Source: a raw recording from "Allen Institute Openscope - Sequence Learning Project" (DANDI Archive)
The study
Head-fixed mice on a running wheel passively watch three 2 s natural movie clips (A, B, C) while two-photon microscopy images four visual cortical areas at two depths each. It asks whether cortical neurons come to predict a learned sequence, and whether this is common to several areas.

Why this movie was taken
It is one of many recordings, not chosen for what it shows. Awake female mouse 688425 (146 days, Cux2-CreERT2;Camk2a-tTA;Ai93), posteromedial visual cortex (PM), 275 µm deep, 62 min into a training session, in the random-order block after 500 A-B-C repeats. GCaMP6f in upper-layer excitatory neurons brightens when a cell fires. Left: fluorescence. Right: same field as dF/F against each pixel's median in this clip, 0% black to +65% white, dim pixels damped. Flickering speckle is noise. 142 frames, 0-59.32 s, about 0.42 s apart, each averaging 4 raw frames; smoothed, motion-corrected by the authors. Pixels 1.21 µm. Onsets (s): grey 2.7, 10.8, 20.8, 32.8, 46.8, 50.8, 52.8; A 0.7, 6.8, 22.8, 24.8, 28.8, 36.8, 38.8, 42.8, 48.8, 58.8; B 8.8, 16.8, 18.8, 30.8, 34.8, 56.8; C 4.8, 12.8, 14.8, 26.8, 40.8, 44.8, 54.8. Running: mostly 17-28 cm/s, but 1 at 30-33 s and 9 at 33-36 s.

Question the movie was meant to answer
Which cells change in brightness, when, and does this relate to the clips, grey screen or running?

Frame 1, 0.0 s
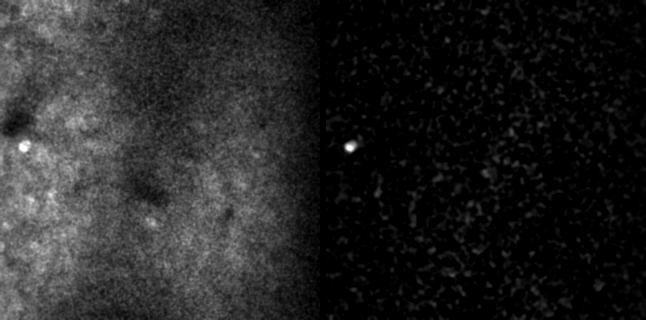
The tissue is upper-layer cortex in PM, a higher visual area that receives input from primary visual cortex and, as known from other work, is also modulated by running. Excitatory pyramidal cells here carry GCaMP6f: spikes open voltage-gated calcium channels, calcium binds the indicator, and the soma brightens within tens to hundreds of milliseconds, then fades over roughly a second. In this mouse line single spikes are often missed (PMC8060029), so a dark cell may still fire a little. The diffuse glow between somata is neuropil, the intermingled dendrites and axons of many labelled cells, while the dark patches are probably blood vessels or their shadows, which contain no indicator. The experiment asks whether these neurons, after 500 A-B-C repeats, respond to particular clips when the order is randomised, or instead follow grey screen or running.

At this moment the population is sparse: one neuron beside a dark, vessel-like gap is far above its own median, so it has probably just fired a burst. Grey has been on screen for 1.3 s and A is still 0.7 s away, so no movie clip is driving it directly. Another soma near the central dark gap is bright in raw fluorescence but not in dF/F, suggesting steady baseline brightness rather than firing. In the close-up, no cell rises convincingly above noise.

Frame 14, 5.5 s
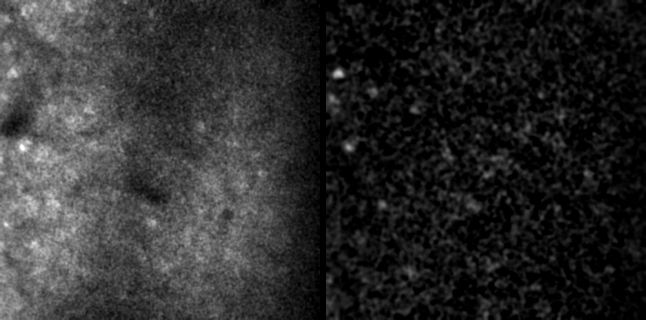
PM stays sparsely active, with neurons mostly firing in ones and twos, but early A briefly recruits a larger group. The vessel-side neuron holds its signal through 0.4 s and is quiet by 1.3 s. At 1.3 s, 0.6 s into A, at least five scattered cells brighten together near the top, at the left edge, right of the vessel and lower left, and diffuse dF/F rises with them, as clip-driven neuropil would. Most are dim a frame later, when two far-side cells appear; the top one lasts to 2.1 s. A top-left neuron fires at 2.9 s, just as A gives way to grey.

In grey, another soma below the vessel rises from 3.4 s and peaks at 3.8 s, and the vessel-side neuron then builds to a second peak at 4.6 s, before C starts at 4.8 s. Both cells therefore fire without a movie on screen. The vessel-side cell has now done so late in two grey periods, perhaps from elapsed grey, internal activity or expected onset. At 5.5 s, 0.7 s into C, both are fading and an upper-left cell brightens, a candidate C response. Running is steady, so gait changes explain little. The soma by the central gap stays constant, supporting a bright baseline.

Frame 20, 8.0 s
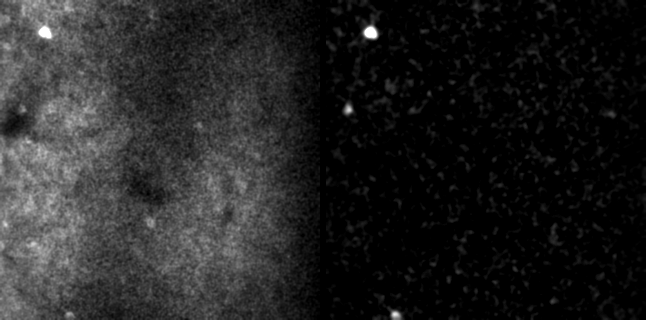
PM now fires a brief cluster of cells during C, then hands over to other neurons in A. At 5.9 s, 1.1 s into C, a left-edge soma and several scattered upper-field cells brighten together, joining the already active candidate C cell. Most decay within two frames, but the left-edge soma stays strong until 6.7 s and is near background by 7.2 s, so it probably kept spiking. A neuron above and right of the central gap peaks at 6.3 s, and one right of the vessel at 6.7 s, just before A. This staggering probably reflects cells tuned to different moments in the clip; since A followed C in the learned sequence, anticipation is also possible for the last cell.

The field is nearly quiet at 7.2 s. By 7.6 s, 0.8 s into A, a top-left neuron and a cell on the vessel's upper margin fire strongly together. At 8.0 s the top-left neuron is still at full strength, the margin cell has dimmed but remains active, and a bottom-edge cell appears. These are candidate A responses. Sustained running cannot readily explain such cell-specific timing, but repeats are needed.

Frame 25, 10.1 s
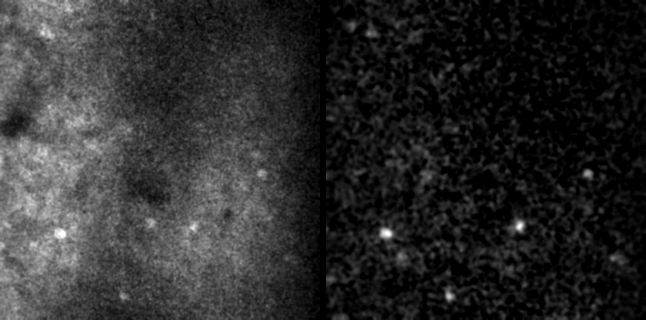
PM switches from the A-active neurons to a new, staggered set as clip B begins, in the order the animal learned. The top-left candidate A cell holds through 8.4 s, then weakens over several frames to less than half by 9.3 s, as expected when firing stops and GCaMP6f releases calcium. The cell on the vessel's upper margin is also still active at 8.4 s and is gone by 9.3 s.

At 9.3 s, 0.5 s into B, a far-side neuron and a lower-left neuron brighten. The far-side cell peaks at 9.7 s, joined by top-left-corner and bottom cells. By 10.1 s both early cells are fading, while a close neighbour of the lower-left cell and a cell right of the central gap fire. Adjacent cells therefore prefer different moments, probably different features of B. The far-side cell is already faintly raised at 8.8 s, leaving late-A or anticipatory firing possible.

Diffuse dF/F also rises during B, probably shared neuropil input driven by the clip, since tissue detail stays equally sharp.

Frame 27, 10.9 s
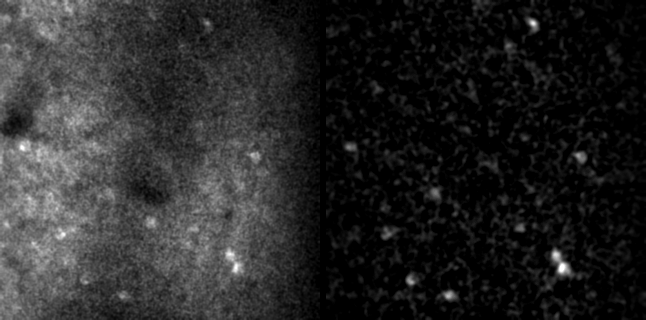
PM swaps its late-B neurons for a scattered, nearly synchronous group as clip B gives way to grey at 10.8 s. The lower-left cell and the cell right of the central gap stay bright at 10.5 s but are close to background by 10.9 s, so their bursts have probably ended and the calcium is being cleared.

By 10.9 s, two touching neurons on the lower right fire strongly, with a top cell, a weaker soma below the vessel and a far-side cell distinct from the earlier B-active one. The bottom cell dims at 10.5 s, then brightens again, suggesting a second burst. These cells may signal B's offset, but each frame averages about 0.4 s and straddles or abuts the switch, so final-scene responses remain possible. The adjacent pair probably shares input, though chance co-firing is possible. Steady running does not explain this abrupt exchange.

Diffuse dF/F begins to fall as B ends, which fits neuropil driven by the clip; tissue detail is no sharper or softer than before, so a focus change is unlikely.

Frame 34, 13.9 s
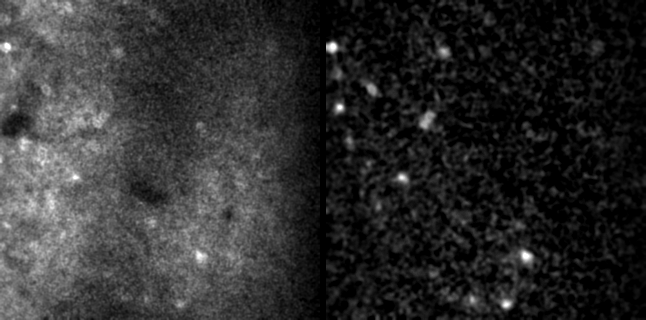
PM falls mostly quiet during grey, where two cells repeat their earlier grey firing in order, and then replays much of its earlier C response. The touching pair fades from 10.9 s to near background by 11.8 s and the far-side cell is gone by 11.4 s, so their firing was a brief event around B's end, not sustained grey activity.

At 11.8 s, 1.0 s into grey, the soma below the vessel fires, as it did at 3.8 s. At 12.6 s, 1.8 s into grey, the vessel-side neuron is at its brightest, with a smaller transient right of the central gap; it then decays through C's first second. It is the cell that peaked at 4.6 s and was weakly active at 10.9 s. This fixed order suggests sensitivity to elapsed grey or, for the later cell, expected onset; random order argues against foreknowledge of C.

The upper-left cell is clear again 0.7 s into C. At 13.9 s, 1.1 s in, the left-edge soma fires strongly with the same scattered upper cells as at 5.9 s, which strengthens the case for scene-locked responses under steady running. Diffuse dF/F rises again, supporting clip-driven neuropil.

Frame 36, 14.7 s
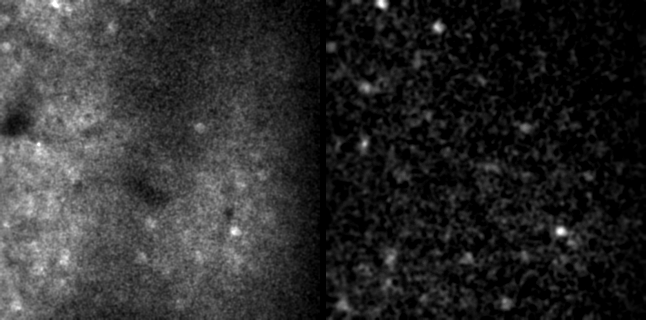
PM moves from its mid-C ensemble to a late-C one, again by exchange rather than a general rise or fall. The left-edge soma and the lower-right neuron, both strong at 13.9 s, decay over two frames and are faint by 14.7 s, as expected once firing stops and calcium is cleared. At 14.3 s, 1.5 s into C, a far-side cell and one above and left of the central gap fire and are near background a frame later, suggesting very brief bursts, perhaps to a single scene.

By 14.7 s another neuron beside a small dark spot on the lower right is strongest, with two top cells and a weaker one just below and right of the vessel. A cell above and right of the central gap rises only slightly, so whether it repeats the 6.3 s response is uncertain.

These last cells fire near C's end. After training, A should follow, so A expectation is possible, but late-scene tuning is simpler. Running stays steady.

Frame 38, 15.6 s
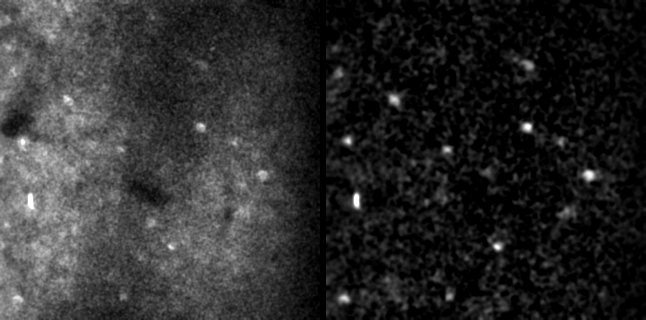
PM exchanges its late-C cells for a new ensemble as C starts again at 14.8 s, where the learned order called for A. The lower-right and top cells that were active at 14.7 s are near background by 15.1 s, so their bursts were short.

The cell above and right of the central gap peaks at 15.1 s, 0.3 s into C, so its slight rise at 14.7 s was probably the start of a strong burst, which lasts through 15.6 s. This is the 6.3 s cell, and it also rose weakly 0.2 s into the previous C, so its timing is not fixed to late C; sensitivity to the clip change or to the unexpected C is possible.

The upper-left cell seen 0.7 s into both earlier C clips is active again but only moderately, from 15.1 s. The strong upper-left neuron at 15.6 s is a different cell, about 75 µm away, and had not fired at this phase before. A far-side cell, one below the central gap and one at the vessel's lower margin join it. The brightest source, left of these, is narrow, about 20 µm long, and appears abruptly: perhaps a dendrite rather than a soma. Running remains steady.

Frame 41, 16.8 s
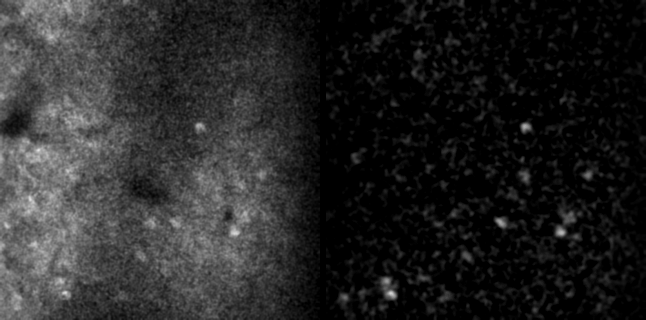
PM works through the rest of its second consecutive C by replacing cells, then becomes sparse as C ends. The strong upper-left neuron decays from 15.6 s to near background by 16.8 s. At 16.0 s, 1.2 s into C, a neuron just left of and below the central gap fires briefly, and one upper cell of the earlier mid-C group returns. The left-edge soma rises only to about a quarter of its 5.9 s signal, so the mid-C ensemble partly repeats but in weaker form, perhaps because C was shown 2 s earlier. At 16.4 s, a cell above and left of the gap fires as the far-side cell rebrightens, suggesting a second burst.

By 16.8 s, the neuron beside the small dark spot is active, repeating its 14.7 s late-C response. Different clips follow (C, then B), which favours late-scene tuning, although learned expectation of A remains possible. Two adjacent lower-left neurons also brighten, too near B's onset to assign. The cell above and right of the gap dips, then partly recovers. The narrow source fades in place over several frames, as a brief dendritic or cellular calcium event would. Steady running explains none of this ordering.

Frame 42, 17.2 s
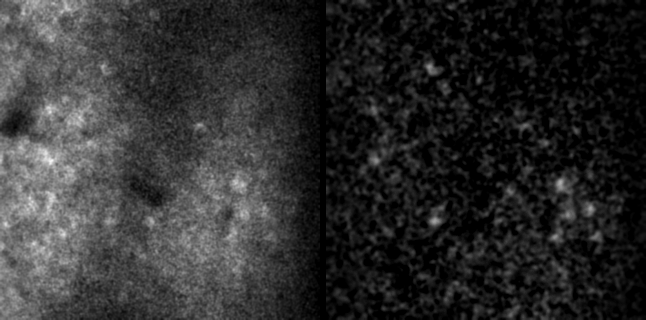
PM exchanges its late-C cells for a new set of weaker responders, 0.4 s into clip B. The adjacent lower-left pair, bright at 16.8 s, is back near background, so it fired briefly around the clip change rather than through early B. The cell just right of and below the central gap also goes quiet, while the neuron beside the small dark spot and the one above and right of the gap keep only faint signals, probably calcium still being cleared.

In their place, a loose group to the right of the central gap rises, with an upper-left neuron, a cell left of and below the gap and a weaker one below the vessel. These are candidate early-B responses, but none clearly repeats the previous B.

Diffuse dF/F climbs again, as during the earlier B, supporting clip-driven neuropil. Dark-gap contrast and tissue sharpness stay within their usual frame-to-frame variation, so focus does not explain the exchange, and steady running offers no obvious cause.

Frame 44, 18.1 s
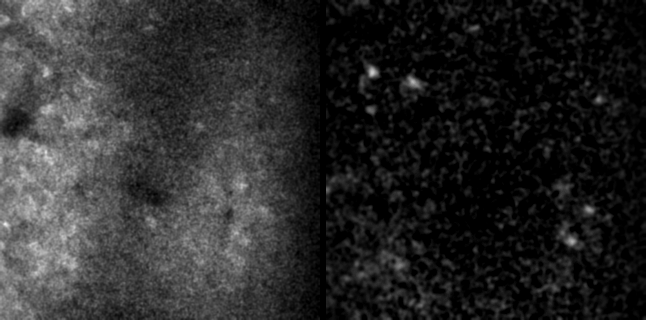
PM replaces its early-B group with a mid-B set while clip B is still playing, so moment-by-moment scene content is a likelier driver than clip onset alone. At 17.7 s, 0.9 s into B, a neuron beside the vessel fires the strongest burst of the interval but keeps only a faint signal by 18.1 s. A ring-shaped top neuron, its GCaMP6f excluded from the nucleus, fades almost as quickly, and a strong soma in the right-hand group rises from 17.2 s then dims.

By 18.1 s, two upper-left neurons and one below the small dark spot take over; the leftmost had begun rising at 17.7 s. A right-hand neighbour stays active throughout, so responses differ in duration. None clearly matches mid-B at 9.7-10.1 s.

Diffuse dF/F falls centrally but persists lower-left, weakening the idea of uniform clip-long neuropil drive. Neither focus, which is stable across these frames, nor steady running explains the fast decays, so short bursts followed by calcium clearance are the simplest reading.

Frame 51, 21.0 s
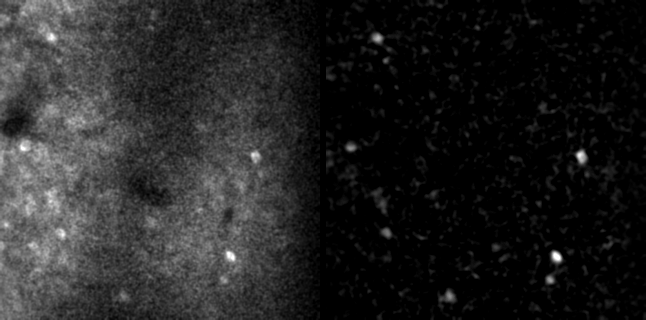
PM runs through a second consecutive B in which some cells repeat earlier B responses at the same moment, then exchanges them for another group when grey arrives at 20.8 s. The previous ensemble is largely gone by 18.5 s. At 19.4 s, 0.6 s into B, a neuron above and right of the central gap fires intensely, with the top neuron that also fired 0.9 s into the preceding B; the top one stays strong to 20.2 s while the other weakens. At 20.2 s, 1.4 s into B, a lower-left neuron peaks with bottom and lower-right cells. The lower-left cell fired 1.3-1.7 s into the first B too, and the bottom cell was active then. Scene tuning is therefore supported, although each B recruits only some of these cells.

By 21.0 s the lower-left and bottom cells have dimmed. The lower-right cell fades as its upper neighbour fires, alongside far-side, below-vessel and upper-left neurons. The upper neighbour and the far-side cell are the same cells that fired as B gave way to grey at 10.9 s, and neither fires strongly at 18.9 s, when B followed B. Movie offset is thus likelier than final-scene tuning, though two repeats are few. Diffuse dF/F falls into grey again; running stays steady.

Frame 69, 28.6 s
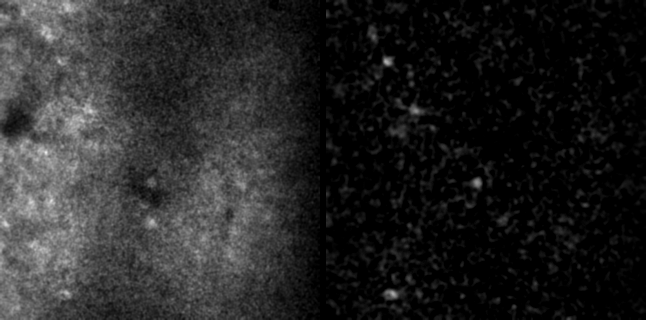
PM repeats its ordered grey firing, falls nearly silent early in A, then builds separate A and C sets. The soma below the vessel is strongest at 21.9 s, 1.1 s into grey, and the vessel-side neuron peaks at 22.7 s, 1.9 s in, the same order and timing as in the two earlier full grey periods. The vessel-side cell was already weakly active from 21.0 s, so it is not purely onset-anticipating.

At 23.6 s, 0.8 s into A, no soma stands out, although diffuse dF/F has risen. The top-left A neuron fires at 24.4 s, 1.6 s into this A, and again by 26.1 s, 1.3 s into the next, after a partial decay, so it must have spiked anew. It is the 7.6 s cell, so its A response now has three repeats, at variable times within the clip.

C recruits scattered upper, top-edge and lower-right cells by 27.3 s. By 28.6 s they yield to upper-left and central-gap neurons, a blurred, branched source, probably a soma with dendrites, and a lower-left cell that also fired as C ended at 16.8 s. The cell beside the small dark spot is absent, weakening its late-C tuning. Steady running explains none of this selectivity.

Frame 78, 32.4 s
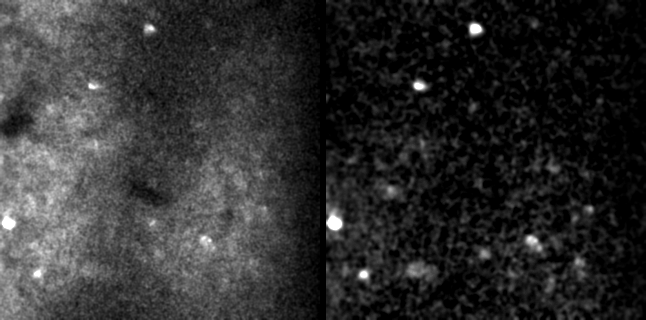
PM passes activity between A-responsive neighbours, then fires unusually strong mid-B bursts while the mouse is nearly still, so running is not needed for strong firing. At 29.0 s, 0.2 s into A, a neuron up and right of the vessel peaks; by 29.9 s it has faded as its neighbour nearer the vessel peaks. A top-left cell fires at 30.3 s, 1.5 s into A. Its centre lies about 7 µm from the earlier A neuron, so it is probably a touching neighbour rather than the same cell.

At 31.1 s, 0.3 s into B, the cell at the central gap's upper edge rebrightens after its late-C activity, then is quiet by 32.0 s. The top neuron that fired during the two previous B clips is intense from 31.6 s and strongest at 32.0 s, 1.2 s into B, again the middle of the clip, which makes it the clearest B response so far. A left-edge cell fires from 32.0 s and by 32.4 s is far stronger, joined by an upper-left, a lower-left and a lower-right cell.

Diffuse dF/F dips around the stop, then rises strongly. Tissue detail stays steady, so B itself or the change in running could drive the bursts.

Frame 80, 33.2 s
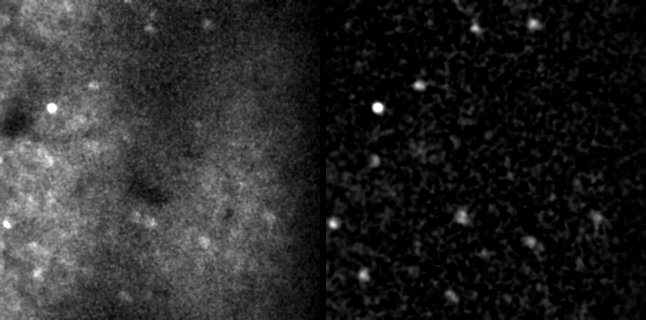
PM exchanges its mid-B ensemble for another group as B gives way to grey at 32.8 s, with one strong burst bridging the switch. The left-edge, top and upper-left cells fade from 32.4 to 33.2 s, and the lower-right cells weaken. This graded decline is expected as firing stops and calcium is cleared.

A neuron just right of the vessel, silent at 32.4 s, is intense by 32.8 s and still strong at 33.2 s. It could be responding to B's last scene or to its offset, and the frame averaging cannot separate them. At 33.2 s, a second top cell and weaker neurons below the vessel, beside the steady soma under the central gap, at the bottom edge and on the far side join it.

This partly resembles the earlier B-to-grey groups: the second top cell is the one that fired at 10.9 s. The lower-right pair does not newly fire, however, so any offset response varies. Running also resumes around 33 s, so movement is a competing trigger. Diffuse dF/F falls again into grey, as expected of clip-driven neuropil.

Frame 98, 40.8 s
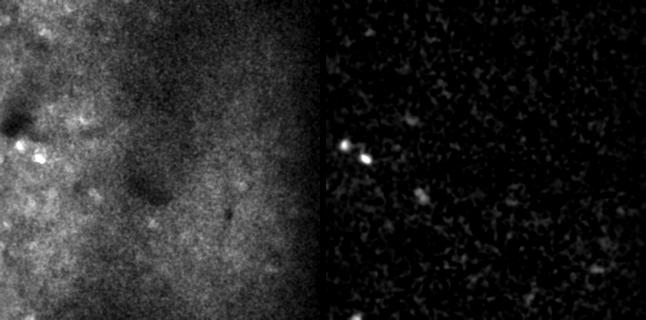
PM moves from a grey group through a muted B to A-linked cells, and the same pair of neurons fires as each of the two A clips ends. At 33.7 s, 0.9 s into grey, a far-side neuron is intense and one at the central gap's upper edge is strong. At 34.1 s the soma below the vessel fires 1.3 s into grey, as in three earlier grey periods, while the vessel-side cell stays silent this time. Only weak, scattered cells respond 1.0 s into B, the B-linked top neuron faintly among them, but a neuron up and right of the vessel is intense at 36.6 s.

The top cell seen at earlier ends of B (10.9, 33.2 s) fires again at 37.0 s as B gives way to A, so grey is not required. An upper-left neuron is intense at 37.4-37.9 s. The top-left A neuron rises weakly at 37.9 s and strongly at 40.0 s, 1.2 s into the repeated A, which supports A responsiveness with variable timing.

Two neurons below the vessel fire together at 38.7 s and more strongly at 40.8 s. A and then C followed, so late-A tuning or a response to clip change explains this better than expected B. One lies about 7 µm from the vessel-side cell and is probably its neighbour. Diffuse dF/F is low at 38.3 s despite A, so neuropil does not simply track clips.

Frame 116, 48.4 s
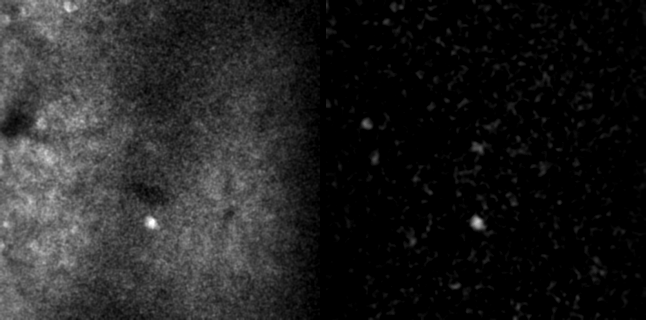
PM moves through separate C, A and C sets, then thins out in grey while one neuron carries a long burst across the switch. The pair below the vessel fades, leaving only a weak trace by 42.1 s, 1.3 s into C. There, a left-edge soma fires with a top cell and a pair at the central gap's upper edge. It lies about 55 µm from the left-edge soma of 5.9 and 13.9 s, so it is a different neuron, and C is now recruiting different cells. Early A recruits a neuron above the small dark spot at 43.3 s, and at 44.2 s, 1.4 s into A, several scattered cells fire together for a single frame. The lower-left end-of-C cell fires as both C clips end, at 42.9 and 46.7 s, with different stimuli following.

The soma below the central gap, steady until now, fires from 42.1 to 42.5 s, late in C, and decays over about two seconds. It fires again, intensely, from 45.9 s, the same phase of the next C, and is still bright at 48.4 s. Its bright baseline therefore does not mean silence. The signal outlasts a single brief burst, so it probably kept spiking. Starting before grey, it is not simply grey-driven. The vessel-side cell shows no clear late-grey burst, further weakening that pattern.

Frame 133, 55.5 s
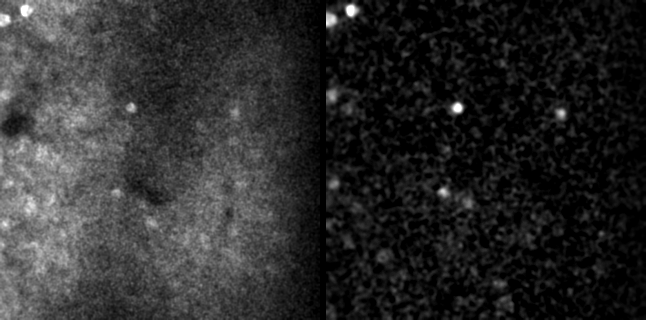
PM thins out through A and the long grey screen, then recruits a much stronger group as C begins. The soma below the central gap weakens by 49.6 s but is still above its usual brightness at 50.9 s and reaches it only near 53 s, so its signal fades over several seconds. At 49.6 s, 0.8 s into A, a neuron just left of and above the small dark spot fires intensely. It is about 40 µm from the early-A cell of 43.3 s, so it does not repeat that response.

A cell below and right of the vessel brightens at the A-to-grey switch, as it did at the ends of two earlier A clips (38.7, 40.8 s), while a lower-right cell stays weakly active through much of grey. Neither the soma below the vessel nor the vessel-side cell repeats its grey burst. By 54.3 s, the vessel's upper-margin cell and one well above the central gap fire before C. The latter is brighter from 54.7 to 55.5 s, so it probably kept spiking; C alone did not start it.

Two top-left neurons are intense early in C. Neither is the A neuron, which lies more than 30 µm away and stays silent. Diffuse dF/F also rises, again consistent with visually driven neuropil, while running stays steady.

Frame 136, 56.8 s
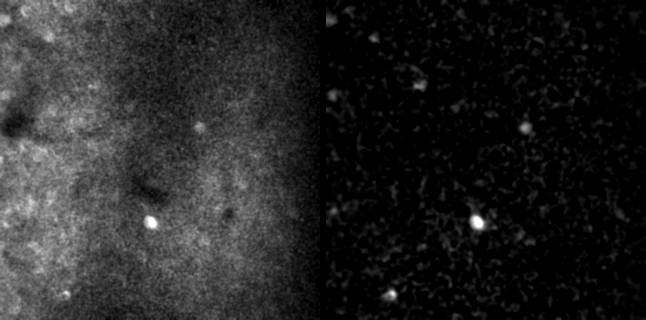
PM replaces its early-C cells with a mid-C group, then thins out as C ends, while one neuron keeps a strong burst going. The soma below the central gap is intense by 56.0 s, 1.2 s into C, the same phase at which it fired in the two preceding C clips (42.1 and 45.9 s). Grey or A came before these clips, so a shared scene is a better candidate than history, though the first four C clips did not recruit it. Short processes from this soma brighten too, as during its earlier bursts, probably dendrites admitting calcium as spikes back-propagate.

A left-edge soma also peaks at 56.0 s. It is the cell of 42.1 s, not the left-edge cell of 5.9 and 13.9 s, and it did not respond in the C between. The top-left pair stays strong at 56.0 s, but drops by 56.4 s. Lower-left, bottom and lower-right cells fire only briefly.

By 56.8 s a cell up and right of the gap appears, with the lower-left neuron that has fired as most C clips ended, so for the latter late-C tuning is likelier than a response to B. Diffuse dF/F falls while C still plays, so neuropil does not simply follow clip presence. Steady running explains none of this.

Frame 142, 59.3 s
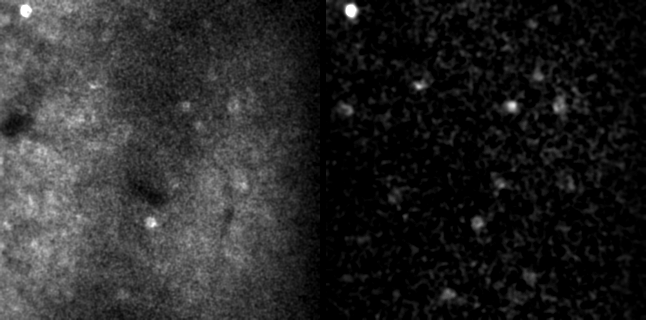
PM moves through a brief early-B burst to a late-B group, and one of its cells strengthens into A. A neuron right of the vessel is intense 0.4 s into B, then fades by 58.1 s. Its neighbour just above, only weak until then, fires at 58.5 s, so adjacent cells again take different moments. The top neuron peaks between them at 58.1 s, 1.3 s into B, repeating its mid-B response of 17.7, 19.8 and 32.0 s.

The top-left cell that was intense early in C at 55.1-56.0 s is bright again at 58.5 s, before A, and most intense at 59.3 s. It is not the earlier A neuron, which stays silent. A did not start this burst but may have added spikes. At 58.9 s the top cell seen at several earlier ends of B fires once more. Other cells, including one up and right of the central gap, join 0.1-0.5 s into A.

The soma below the gap declines gradually across B, slower than other cells here and slower than GCaMP6f usually clears after one burst, so sparse spiking probably continues. Under steady running, this minute supports sparse, partly clip-linked but variable responses, without clear evidence of sequence prediction.

